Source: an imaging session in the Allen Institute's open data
# Contrast quiets most inhibitory neurons in a patch of visual cortex, and a 4 Hz rhythm interrupts those it excites

Inhibition in visual cortex is usually pictured as rising with the stimulus, to keep excitation in check. In this patch of one mouse's primary visual cortex, only about one recorded inhibitory neuron in seven behaved that way. Three quarters did the opposite. They were highly active in front of an empty grey screen and grew quieter as a pattern grew stronger.

The minority that did follow contrast could be interrupted. When the mouse stood still, a slow pattern of middling contrast threw the inhibitory network into a brief 4.3 Hz oscillation on nearly half of trials. While it lasted, those cells gave almost no sustained response, and when it ended they answered the pattern that had been there all along. Fast motion brought a third surprise: a small set of cells whose response took more than a second to build.

## The cells and the experiment

Cortical inhibitory neurons come in several families. From other work, parvalbumin (PV) and somatostatin (SST) cells mainly inhibit excitatory neurons, while VIP cells and SST cells inhibit each other. Lamp5 and Sncg cells make up most of the rest. This mouse, a seven-month-old female, expressed the fast calcium indicator jGCaMP8s under a driver common to all inhibitory families. The cells carry no family labels here, so every such assignment below is a guess.

The recording followed 112 cell bodies at 43 frames per second. Of these, 55 lay 180 µm deep, in layer 2/3, and 57 lay at 305 µm, near the top of layer 4. No cell appeared to be recorded twice. The mesh of inhibitory axons and dendrites between them, the neuropil, gave a pooled signal of its own. Activity is given as the percentage rise in fluorescence over baseline (ΔF/F), and differences as points on that scale.

The mouse had no task and was free to run on a disc, which it did 41% of the time. It saw 1,090 drifting gratings in eight directions, each for 2 s with 1 s of grey between, plus 30 blank trials. Two blocks varied contrast from 5% to 80% at a drift rate of 1 Hz. Two varied drift rate from 1 to 15 Hz at 80% contrast. Six minutes of grey divided the hour. The logged stimulus times ran 20 s early and were corrected from the neural responses, so latencies are good only to a few hundredths of a second. No pupil or eye measurements were available.

## 1. Contrast turns most of these cells down

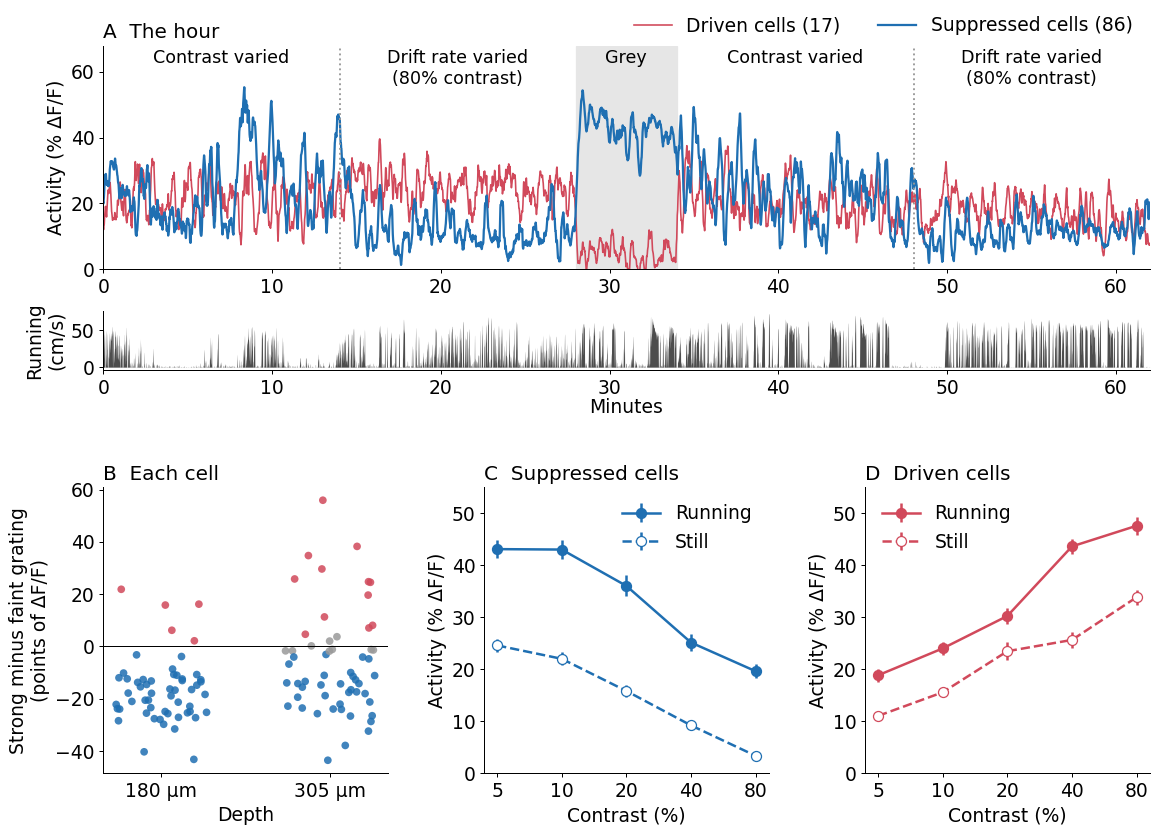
Eighty-six of the 112 cells (77%) were less active during strong gratings (40–80% contrast) than during faint ones (5–10%). These suppressed cells fell from 35% ΔF/F at the lowest contrast to 12% at the highest. Seventeen driven cells (15%) went the other way, from 14% to 40%, and nine showed no clear difference. This was more than a preference for faint patterns, since the strongest gratings pushed 73 cells below their level on blank trials.

Suppressed cells were the majority at both depths (panel B): 91% of the upper plane and 63% of the deeper one, which held 12 of the 17 driven cells. That gap is uncertain, since it nearly closed without neuropil correction (91% against 84%). All the driven cells, and 55 of the suppressed cells, distinguished among grating directions.

The division was robust. All 80 cells identified as suppressed in the first half hour kept their sign in the second, as did 16 of 17 driven cells. The suppressed count was 89 with the mouse still and 79 with it running. The surrounding neuropil also dimmed with contrast, but subtracting it in full still left 78. The driven count was more sensitive, ranging from 8 with no subtraction to 22 with full subtraction.

VIP cells are known to prefer low contrast and to be suppressed by high contrast, with SST cells tuned the opposite way (Millman et al., 2020). One likely mechanism is that a large, strong grating recruits SST cells, which inhibit their neighbours. But 91% is too many to be VIP cells alone. In molecularly identified neurons, half-second gratings inhibit Sncg cells and some Lamp5 and VIP cells, while responsive PV and SST cells are almost always excited (Bugeon et al., 2022). Here suppression took about a second to develop fully, so longer gratings may extend it across more families. Alternatively, imaging favoured bright, tonically active cells and missed many others.

## 2. Grey is their active state, and they take seconds to return to it

When the gratings gave way to prolonged grey, the two groups traded places (panel A above). Suppressed cells averaged 43% ΔF/F on grey, against 12% across the blocks of high-contrast gratings, and they stayed high for all six minutes. Driven cells fell from 21% to 5%. Running does not explain this. With the mouse still, the suppressed cells' figures were 37% and 8%.

The return was gradual. On the 15 blank trials in those blocks, suppressed cells climbed from 9% to 18% in the first second of grey, to 29% after two seconds and to 35% after three. The usual one-second gap was therefore too short, and each grating found them still marked by the last. They entered a trial at about 32% after a faint grating and 16% after a strong one. With running accounted for, the previous grating's contrast weighed 28% as much as the current one's, and significantly lowered 55 of the 86 cells. The carry-over was about three times larger in the upper plane, and was no longer clear two trials later. Driven cells as a group showed none.

Little accumulated over the hour. Relative to the preceding gap, strong gratings lowered the suppressed cells by 10 points in the first contrast block and 11 in the second. They raised the driven cells by 28 and then 26.

These cells thus hold a memory of contrast a few seconds long. Slow calcium handling may contribute, although the group's signal could fall with a time constant of only 0.3 s. Slow synaptic inhibition, or adaptation of their excitatory input, are plausible causes. Either way, the pause between stimuli was not a resting state for this circuit.

## 3. Middle contrasts set off a 4.3 Hz rhythm in the still mouse

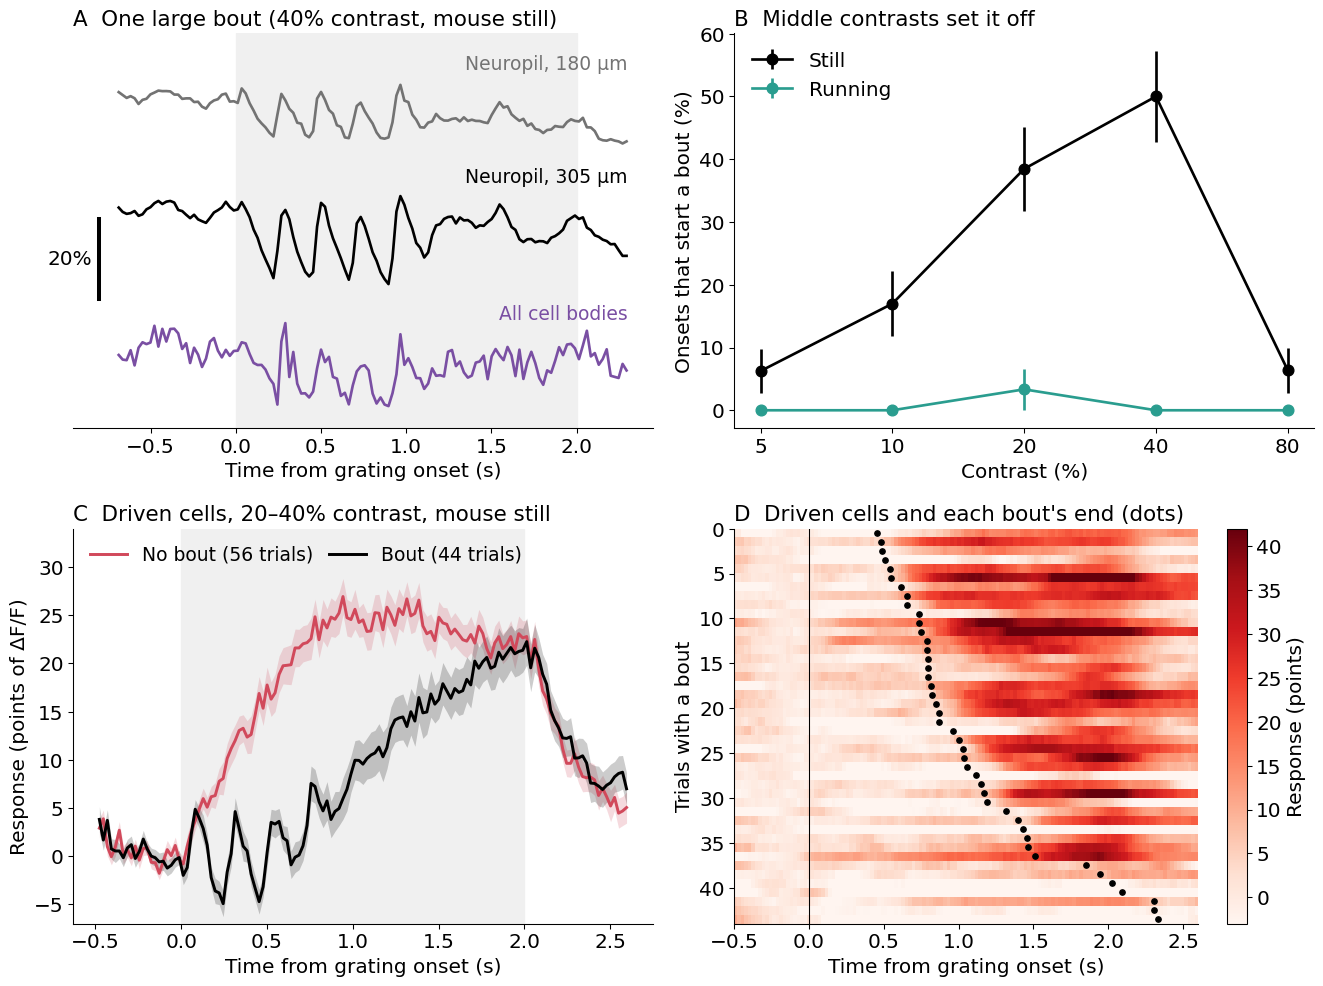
On about 160 occasions the inhibitory neuropil broke into large waves (panel A). The frequency was stereotyped, with a median of 4.3 Hz and four fifths of bouts between 4.0 and 4.9 Hz. A typical bout lasted 0.6 s, just two or three cycles, and spanned a fifth of the deeper neuropil's mean brightness. The longest lasted 2.3 s. Suppressed and driven cells moved nearly in step: 110 of the 112 pulsed with the wave, and 78 still did, more weakly, after the neuropil was subtracted in full.

The rhythm nearly always came with a still animal and a change on the screen. Only two bouts occurred during running. Of the 160, 105 began within 0.4 s of a grating's appearance and 43 just after its disappearance. None occurred during the long grey period, where the mouse's time spent still would have predicted about a dozen, although it never rested there for long.

Among 1 Hz gratings, the best trigger was not the strongest (panel B). In the still mouse, a grating's onset started a bout on 6% of trials at 5% contrast, 17% at 10%, 38% at 20% and 50% at 40%. At 80% contrast the rate collapsed to 6%. This peak appeared in both halves of the session. When the mouse was running, just one of 180 onsets in the same blocks started a bout. High contrast did not itself prevent the rhythm, however. At 80%, gratings drifting at 4 Hz started a bout on 45% of still trials, and 15 Hz gratings a very short one on 26%, though 2 and 8 Hz gratings seldom did.

The waves were not a copy of the stimulus: 1 Hz and 15 Hz gratings both produced about 4.3 Hz, and 4 Hz gratings about 5 Hz. Brain movement is also an unlikely source. The disc was stationary, nearly every cell brightened together, and each cycle had the fast rise and slower fall of a calcium signal.

Visually evoked 3–5 Hz oscillations are known from electrical recordings in mouse visual cortex (Einstein et al., 2017) and have been tied to the loop between thalamus and cortex (Nestvogel and McCormick, 2022). This is probably the same rhythm, seen through the inhibitory network. The contrast dependence invites a guess. A moderate input may kick the resting loop hard enough to make it ring, whereas a strong, slow grating holds it in steady firing. Familiar stimuli are reported to promote similar oscillations (Gao et al., 2021), but bouts did not multiply within this hour: there were 90 in the first half and 70 in the second, when the mouse ran more.

## 4. During the rhythm, the visual response is put on hold

Gratings of 20–40% contrast sometimes started a bout and sometimes did not, so the same stimuli can be compared in the same still animal (panel C). On 56 trials without a bout, driven cells rose by 16.5 points between 0.2 and 0.8 s after onset. On 44 trials with a bout they rose by 0.7. They gave a small pulse on each cycle and fell back between pulses. All 17 cells responded less, 15 of them significantly. None of 5,000 shuffles among trials of matched contrast and orientation gave so large a difference, and it remained with no neuropil correction or with full subtraction.

The response was postponed rather than lost. By the end of the grating, the two kinds of trial had nearly converged, at 20 and 22 points. Driven cells took a median of 0.3 s to reach a sustained rise of 10 points on ordinary trials and 1.1 s on bout trials. Longer bouts meant longer waits (rank correlation 0.50), and the rise typically came 0.1–0.2 s after the bout ended (panel D).

A generally drowsier mouse would be expected to respond weakly throughout the grating, which fits this release poorly. Nor did the time since the mouse last ran differ reliably between the two kinds of trial. A brief dip in arousal that causes both the rhythm and the delay cannot be excluded.

Einstein and colleagues found that such oscillations reduce the responsiveness of cortical neurons. Here the loss was nearly complete in the very interneurons that track contrast. That argues against their sustained firing being what closes the gate. More probably, their excitatory input arrives only in pulses until the rhythm stops.

## 5. Fast motion suppresses with little help from the driven cells, and lets go sooner

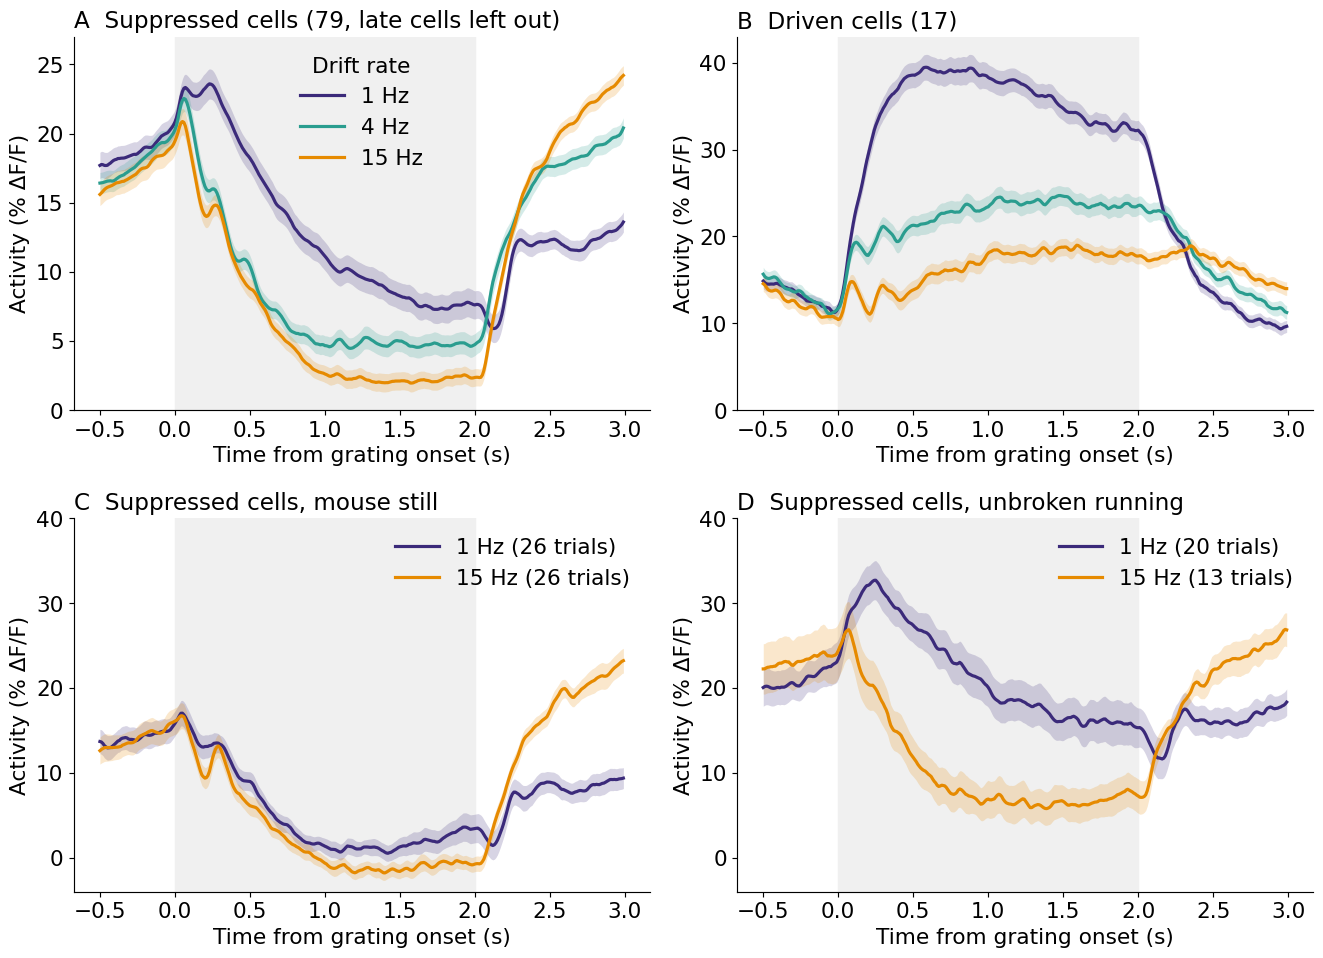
If the driven cells were the sole source of suppression, the two should grow and shrink together. Changing the drift rate pulled them apart (panels A and B). The driven cells' response fell from 23 points at 1 Hz to 5 points at 15 Hz, and 13 of the 17 preferred the slowest grating. They had been identified with slow gratings, which favours that result, but the whole population agreed: 32 cells were excited at 1 Hz, against 12 at 8 Hz and 16 at 15 Hz.

Suppression, meanwhile, was at least as deep. Leaving aside the late cells described next, suppressed cells ended a 15 Hz grating at 2% ΔF/F and a 1 Hz grating at 8%. How soon they fell depended on the animal. In the still mouse, both rates pushed them below their starting level at about 0.1 s and then to the floor (panel C). During unbroken running, fast gratings acted almost as quickly, but a slow grating first excited the cells by about 10 points and suppressed them only after 0.8 s (panel D).

Recovery was quicker after fast motion in either state. Between half a second and a second after the grating vanished, the cells had recovered to 22% following 15 Hz but only to 12% following 1 Hz. The difference between fast and slow gratings was significant in 67 of 79 cells and was, if anything, larger in the still mouse.

This suggests two routes to silence. Slow gratings recruit the driven cells and leave a lingering suppression, as slow inhibition from SST cells might. Fast gratings leave a shorter trace, and perhaps act by withdrawing excitation, or through a few fast-tuned inhibitory cells. Three driven cells did prefer 15 Hz. An excitatory response to the end of fast motion could also speed the recovery. One further result counts against a simple seesaw. Across repeats of strong gratings, the two groups rose and fell together (correlation 0.41), and once running and the rhythm were accounted for, no reliable relation remained in either direction.

## 6. One cell in ten answers fast motion more than a second late

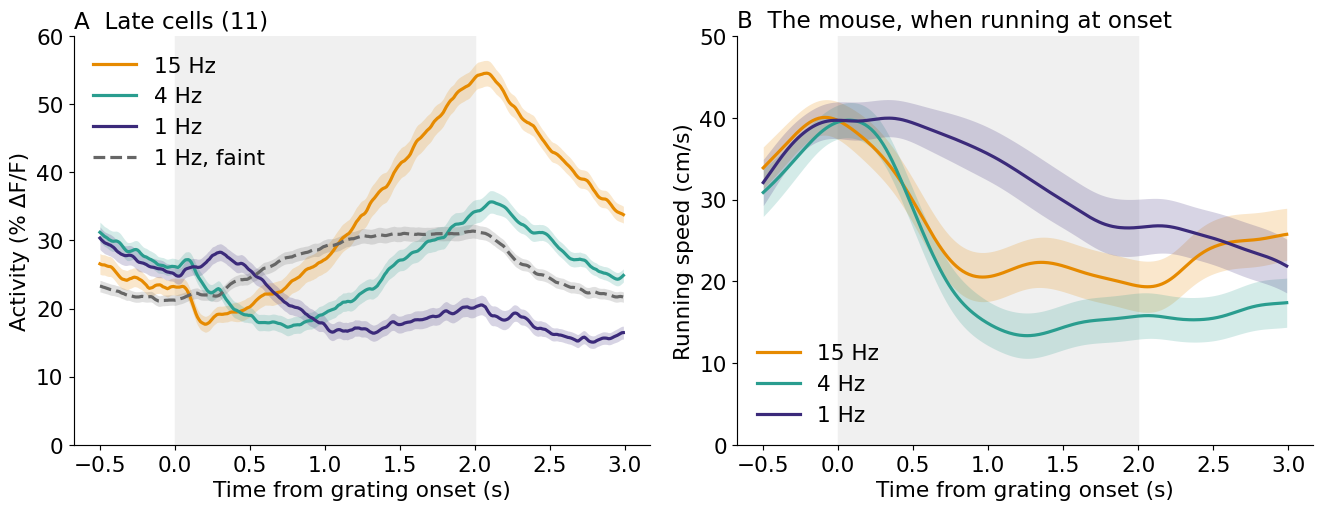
Eleven cells, five in the upper plane and six in the deeper, stayed flat or dipped when a fast grating appeared and then climbed until it ended (panel A). In the last half second they stood 15 points above their starting level at 8 Hz and 24 points above it at 15 Hz. At 1 Hz they stood 8 points below it, and seven of them belonged to the suppressed group. They reached half their peak a median of 1.6 s after onset, whereas driven cells took 0.15 s with a strong slow grating.

Every cell picked out this way in the first half of the session rose again in the second. Seven met the criteria without any neuropil correction, while the tissue around them was dimming. The climb was absent on blank trials, so it was not anticipation of the regular trial timing. Running strongly amplified it, from 7 points in the still mouse to 39 during unbroken running. Yet unbroken running with a strong slow grating produced no climb at all. Faint slow gratings did lift these cells, by 9 points, but that rise came earlier and levelled off.

Some interneurons are known to gain sensitivity over seconds of stimulation, including VIP and PV cells (Heintz et al., 2022). These late cells may be a version of that which favours fast motion, produced by facilitating synapses or by an inhibition that wears off. Because they were still rising when the grating ended, their full response is unknown. A half-second fast grating would have classed them as silent or suppressed.

## 7. Running lifts both groups, and fast motion opposes it twice

Running raised both populations (first figure, panels C and D), as expected from work showing that locomotion can boost SST as well as VIP cells during vision (Dipoppa et al., 2018). With the strongest slow gratings, pooled across all blocks, unbroken running took driven cells from 30% to 47% ΔF/F. It added 20 points to the suppressed cells during faint gratings and 16 during strong slow ones. During gratings of 4–15 Hz it added only 6, although the mouse ran at a similar speed (43 against 47–48 cm/s). Fast motion therefore removed most of the running signal from these cells, plausibly by holding them too far below threshold for it to show.

Fast motion also stopped the mouse (last figure, panel B). When it was running at onset, it halted within 1.5 s on 65% of trials at 4–15 Hz, typically after 0.8 s. It halted on 30–40% of trials at 1 Hz, depending on the block, close to the 32% for comparable moments on grey. The halt did not cause the suppression, which began before the mouse slowed and also occurred when it kept running or never ran. Whether visual cortex had any part in the halt is unknown.

## What the circuit seems to do

In this one mouse, a strong pattern changed which inhibitory cells were at work. A large population, spread across both depths, was active when there was little to see, and a much smaller one took over as contrast rose. If the first group mainly inhibits other interneurons, as VIP cells do, it would keep the cortex sensitive in an empty scene and withdraw that help for a few seconds after each strong stimulus. That remains a guess, since no excitatory cells or connections were measured. What the session does show is that the handover is conditional. Fast motion quiets the first group while barely recruiting the second, and when a 4 Hz rhythm arises in the still animal, the second group's response comes most of a second late.

